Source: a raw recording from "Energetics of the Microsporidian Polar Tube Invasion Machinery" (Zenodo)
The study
The authors film live spores of the microsporidian Anncaliia algerae in a polar tube firing (germination) assay. The medium contains 0 (control), 0.5, 1, 2, 3 or 4% methylcellulose, a thickener that raises its viscosity.

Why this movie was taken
It is one of many clips, each cropped by the authors in space and time around one spore, collected so that firing can be compared across viscosities. Other spores and their tubes may be in view, and the record does not mark which spore is number 10. There is one greyscale transmitted-light channel (exact contrast method uncertain) and no fluorescent marker; brightness reflects refraction and focus. The field is 35.8 by 57.2 µm at 0.1524 µm per pixel, with 101 frames 7.59 ms apart (about 132 per second), from 0 to 0.76 s. Time 0 is only the clip start; the germination trigger, its timing and the temperature are unknown. All frames are kept, with light smoothing and a fixed nonlinear contrast curve that boosts faint detail, so grey levels are not linear. Anything out of focus may be faint or lost.

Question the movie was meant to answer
What does a spore's polar tube do over time in 1% methylcellulose, and how does this compare with other viscosities?

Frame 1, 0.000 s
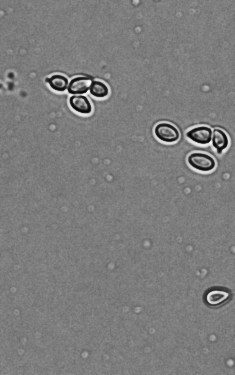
Each spore is a dormant, walled microsporidian cell about 4 µm long, packed with a harpoon-like infection apparatus. From other work on *A. algerae* and its relatives, the polar tube is anchored at the spore's anterior end and coiled around the contents behind it. On germination, internal pressure, probably osmotic and linked to the swelling posterior vacuole, breaks the thin apical wall. The tube then turns inside out as it shoots forward to many times the spore's length, and the infectious sporoplasm, nuclei included, squeezes through it toward a host cell. The tube must push against its surroundings and move fluid and cargo through a very narrow bore, so thickening the medium with 1% methylcellulose tests where the energy is spent.

At this moment none of the grouped spores has a visible extended tube. Nine spores lie in two groups of four plus one alone, most with intact outlines and textured interiors, although the coils cannot be resolved. Two carry a small knob at one end, which could be an early or stalled extrusion, or attached material. The lone spore narrows to a point, perhaps its apical pole, and a faint, thin line already runs from that point to the field edge; it may have fired before the clip began. Its reversed contrast suggests that it lies at a different focal height. One frame cannot distinguish resting spores from primed ones, nor exclude a tube out of focus.

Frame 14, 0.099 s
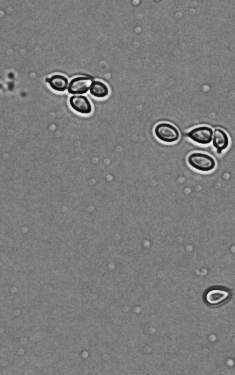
The pointed spore in the right-hand group has begun to germinate. Its tapered end holds its shape for about 0.07 s, starts to change at 0.076 s, and by 0.099 s carries a short, dark projection, roughly half a micrometre to a micrometre long, aimed at the neighbouring spore. This is most likely the polar tube starting to emerge, which marks that end as the anterior pole. The wait followed by a change within a few frames fits a threshold event: pressure inside probably built up until the thin apical wall gave way, and the tube began to turn out. The rupture itself is not resolved, and so little tube is out that its speed cannot yet be judged.

From the same moment the firing spore slides backward by about 0.1 µm and nudges the spore behind it by about half as much, while the other grouped spores stay still. That is the reaction expected if the emerging tube pushes on what lies ahead. The spore's interior begins to change slightly, but its size holds, so there is no sign that the bulk of its contents has left. The two knobs on other spores do not grow, which makes an actively advancing tube there less likely; stalled extrusions or attached material remain possible.

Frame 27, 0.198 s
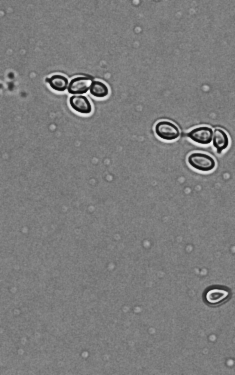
The polar tube crosses to the neighbouring spore, appears to pause, then pushes past it, which confirms the firing suspected at 0.099 s. The projection spans the gap of roughly 1 µm by about 0.11 s. No further advance is then visible until 0.159 s, and the firing spore's interior almost stops changing. Between 0.159 and 0.175 s the neighbour jumps about 0.3 µm sideways and turns slightly, while the firing spore stays put, so the tube is probably shouldering it aside. The pause may be a stall against the neighbour, but in this dataset an unobstructed 1% spore also crept for about 70 ms before accelerating, so a normal slow start would look similar.

From about 0.167 s, a dark line, roughly in line with the tube, sharpens across the neighbour's lower interior. The tube is probably sliding over or under that spore, but penetration cannot be excluded, and a tilt of the spore could also change its texture. At 0.198 s a small dark nub just shows at the neighbour's far edge, perhaps the tip coming through.

Inside the firing spore, the contents begin to rearrange faster after the jump, and the oblique dark structure toward the rear breaks up. Bystander spores do not change, so this is not a shift in focus of the whole field. Cargo transfer is not resolved.

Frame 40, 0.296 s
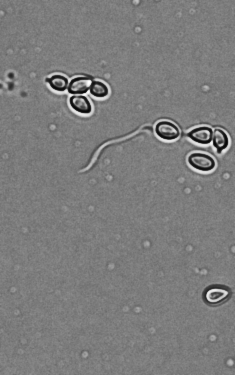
The polar tube is now in rapid extension. It emerges clearly on the far side of the neighbouring spore by 0.205 s, in line with the track seen earlier, and reaches about 14 µm beyond it by 0.296 s. This supports passage over, under or through that spore, although discharge from the neighbour itself is not strictly excluded. The visible tip averages roughly 150 µm/s but unevenly, from under 100 µm/s at first to nearly 200 by the end, probably because pressure is driving eversion faster. Some early acceleration could reflect clearing the obstacle or coming into focus, and travel in depth is missed. The tip follows a winding course while the shaft behind it shifts only slightly sideways. This fits new tube turning out at the tip rather than the whole tube sliding forward, and would limit drag along the shaft in the thickened medium.

The firing spore's contents reorganise most during this burst. A pale, rounded zone with a dark rim appears in the rear half around 0.205 s; by about 0.25 s the dark structures merge into one core, and a pale space opens between it and the rear wall. Coil leaving the spore and an expanding posterior vacuole could both contribute; in *Nosema bombycis* that vacuole expands and presses the contents into the tube [PMC10865828]. The wall outline changes little, and nothing labels the cargo, so sporoplasm transfer remains unproven.

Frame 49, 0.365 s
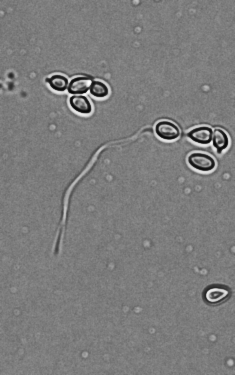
The polar tube keeps everting fast. Its visible tip adds about 13 µm in 69 ms, reaching roughly 27 µm of path beyond the neighbouring spore. That averages about 190 µm/s, with the fastest steps near 0.31 s (about 250 µm/s) and somewhat slower ones later. The unevenness is comparable to the uncertainty in locating a fading tip, so sustained braking by methylcellulose is not established. The spore evidently still has enough pressure and unspent tube to drive growth.

The older bends stay nearly in place while the newest length turns and straightens, which strengthens the case for eversion at the tip. The shaft is not perfectly fixed, however: the part near the neighbour fades and looks doubled from about 0.334 s, probably because it moves in depth. The paired lines at the tip by 0.350 s likewise suggest a tube leaving focus, not branching.

The firing spore keeps its outline, and no sporoplasm is visible, so cargo delivery remains unproven.

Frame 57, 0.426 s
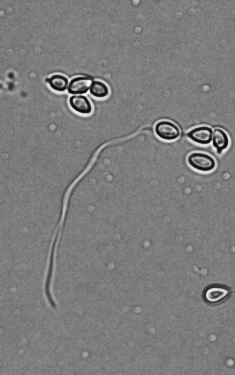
The polar tube is still everting but appears to be slowing. Its tip adds roughly 9 µm in 61 ms, taking the visible path to about 36 µm beyond the neighbouring spore. Speed falls from about 170 µm/s before 0.39 s to about 125 µm/s afterward, below the previous average of 190. As the tube lengthens, driving pressure may be falling while friction inside it rises and thickened fluid adds drag. Growth into depth could give the same apparent slowing, so the cause stays open.

The newest length curves and by 0.418 s its tip hooks back toward the side of the firing spore, while older bends hold their place. This again favours eversion at the tip, with the direction set by whatever is turning out there. The distal tube's dark centre with bright edges stays continuous as it grows, so the paired lines noted earlier mark a different focal height more than a tube being lost from focus.

The firing spore keeps its outline, and no sporoplasm emerges.

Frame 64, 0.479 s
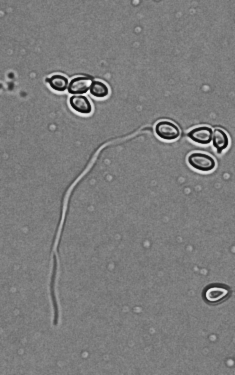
The polar tube is decelerating sharply and may be nearing the end of eversion. Its path grows by only about 2 to 2.5 µm in 53 ms, to roughly 38 µm beyond the neighbouring spore. Tip speed averages about 50 µm/s, falling from about 90 µm/s at the start to 25-30 µm/s by the end. This sustained drop strengthens the slowing suspected at 0.426 s. The tip keeps similar contrast, so steep growth into depth is less likely, though not excluded. Probably little uneverted tube remains or driving pressure is nearly spent; added drag in methylcellulose may contribute, but this spore alone cannot show that.

The distal hook relaxes and straightens, shifting sideways by about 1 µm, while older bends stay put. The young tube is therefore flexible, and some tip motion is straightening. The bright-to-dark transition moves about 3.5 µm tipward, probably because the shaft changes height; passing cargo cannot be excluded. The spore keeps its outline, and no sporoplasm appears at the tip.

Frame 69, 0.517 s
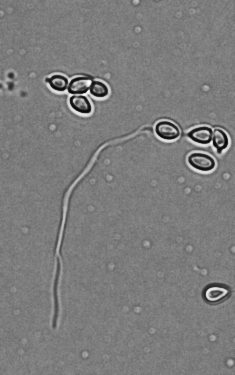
The polar tube has almost stopped everting. Its tip gains only about 0.5 to 0.6 µm in 38 ms, roughly 15 µm/s, leaving the visible path near 38 to 39 µm beyond the neighbouring spore. The deceleration noted before has become a near-plateau. Probably the coiled store of tube is almost used up, but pressure too low to turn out what remains would look similar, and 1% methylcellulose cannot be singled out as the cause.

The distal shaft is still relaxing: its bend flattens and slides sideways by about 0.5 µm, while the proximal bends hold. Straightening adds little length, so a trace of real eversion probably continues. The bright-to-dark transition advances by only about 0.3 to 0.5 µm, slowing along with the tube, which fits a settling change in height better than cargo streaming through, without excluding cargo transport. The firing spore keeps its outline, and no sporoplasm droplet appears at the tip.

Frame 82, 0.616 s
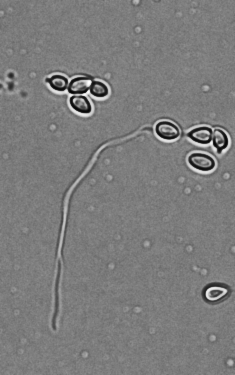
The polar tube has effectively stopped everting and entered a static phase. Its tip creeps only about 0.3 µm, mostly before 0.585 s, then shows no measurable advance, so it averages about 3 µm/s against roughly 190 at its fastest. The visible path stays near 39 µm, or about 44 µm counting the stretch past the neighbouring spore, built over about half a second since emergence. The smooth decline to a stop fits an exhausted coil or a balance between residual pressure and resistance; which one is not visible here.

The distal shaft finishes relaxing with a sideways shift of a few tenths of a micrometre and a slight crook at its end. The bright-to-dark transition moves less than 0.5 µm alongside this settling, so it gives no sign of cargo streaming.

In other *A. algerae* work, full extension is followed by a static period, then sporoplasm expulsion and shortening. Here the tube neither shortens nor releases a droplet, and the spore keeps its outline, so delivery remains unproven.

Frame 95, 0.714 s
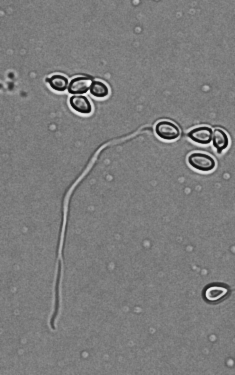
The fired polar tube stays in its static phase: eversion has stopped, and only the last 1 to 2 µm is still changing shape. The slight crook seen at 0.616 s sharpens gradually, its bend moving sideways by about 0.3 µm. The tip ends up about 0.2 µm closer to the spore, which bending alone can explain, so this is not evidence of shortening. A J-shaped hook at the tip of extruded *A. algerae* tubes is known from other work [PMC10468886], so the crook may be the tube's own tendency to curl; a trace of residual eversion buckling it against the thick medium or an unseen surface is another possibility.

The rest of the shaft and the bright-to-dark transition hold still, so the transition gives no sign of moving cargo. The firing spore keeps its outline and no droplet forms at the tip, so the sporoplasm has probably not been expelled, although transport inside the tube would be hard to see.

The faint, short line at the lone spore's pointed end is unchanged from the start of the clip and has simply moved with the spore. It may be a tube that fired earlier, but it is not a new emergence.

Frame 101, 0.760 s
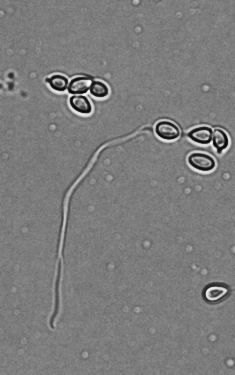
The polar tube ends the clip fully stalled: nothing more everts, and only the last 1 to 2 µm still bends. The terminal crook tightens slightly and the tip draws back by about 0.1 to 0.2 µm, close to the limit of measurement. Because the shaft and its bright-to-dark transition hold still, this is more likely slow curling of the flexible end than shortening of the tube.

The firing spore keeps its outline and no droplet forms at the tip, so this clip captures eversion but not demonstrable sporoplasm delivery. The static phase has lasted less than 0.2 s. In a 0% methylcellulose clip of the same dataset, a compact dark body, probably the sporoplasm, appeared at the tip about 1.2 s after growth stopped. Its absence here therefore does not show that delivery failed.

Overall, this spore shows slow visible emergence with a pause at the neighbour, rapid extension near 190 µm/s as its contents reorganise, then smooth deceleration to a plateau near 44 µm. Whether 1% methylcellulose shaped that course needs comparison with other spores.

The faint line at the lone spore's point persists without growth; the field edge prevents deciding whether it is an older tube.

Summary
A microsporidian spore stores a coiled polar tube that internal pressure, probably osmotic, is thought to turn inside out, making a conduit for the infectious sporoplasm. The pointed spore in the right-hand group looked quiescent for about 0.07 s, then began to change at 0.076 s, slid back about 0.1 µm and carried a short projection by 0.099 s. The tube spanned the gap to the neighbouring spore by about 0.11 s and showed no further advance until 0.159 s. The neighbour then jumped about 0.3 µm aside by 0.175 s. Tube emerged clearly beyond it by 0.205 s and extended rapidly, averaging about 150, then 190 µm/s, while the firing spore's contents visibly reorganised. Growth slowed after about 0.39 s, fell to 25-30 µm/s by 0.479 s, and had effectively stopped by 0.616 s. The visible path was then about 39 µm beyond the neighbour, or 44 µm in all. Older bends held their place while new length appeared distally, which favours eversion at the tip. To 0.760 s, only the tube's end curled further. The spore kept its outline and no droplet formed, so sporoplasm delivery was not demonstrated.

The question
The movie answers the question partly. It clearly shows one tube's time course in 1% methylcellulose: emergence (0.099 s), rapid extension (0.296 s), slowing with a hooked tip (0.426 s), and a plateau (0.616 to 0.760 s). Visible extension took about half a second. Lengths and speeds are projected minima, because travel in depth is missed and the neighbour hides early growth and may have slowed it. The movie cannot show how viscosity changes firing: it contains one clear firing and no control or thicker medium. Falling pressure, an exhausted coil, internal friction and medium drag could all produce this slowing. A tube in a 0% clip of the same dataset also slowed, stopped at roughly 43 to 46 µm and curled at its tip, so none of these features is by itself a sign of methylcellulose. That tube showed a probable sporoplasm at its tip only about 1.2 s after stopping, so this clip probably ends too early to judge delivery. Many unobstructed spores at each concentration are needed.

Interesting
First, the tube pauses at a neighbouring spore, displaces it abruptly and passes it. It could slide around the wall or pierce it; sliding is more likely, but confidence is only moderate. The pause could be a stall or a normal slow start, which an unobstructed 1% spore also showed. Fast imaging at several depths with a wall stain, or electron microscopy afterward, would distinguish sliding from piercing.

Second, the distal tube hooks by 0.426 s, straightens by 0.616 s, then curls again by 0.760 s while proximal bends hold. The motion is clear; its cause is not. J-shaped tips are known in this species [PMC10468886], so the final curl may be built in. Fresh tube may be more flexible, or the older shaft may be held by surface contact or drag. Firing away from surfaces and measuring stiffness with optical tweezers along the tube would help.

Third, the firing spore's interior changes most between about 0.17 and 0.31 s, during the burst of extension, then settles, while bystanders stay constant. An expanding posterior vacuole, departing coil or moving cargo could each explain it. Labels for the vacuole membrane and nuclei would separate them. The lone pointed spore, by contrast, only drifts about 0.6 µm, mostly across its long axis and with a nearby particle; the faint line at its point is there from the start and does not grow, so it is not firing now, though it may have fired earlier.

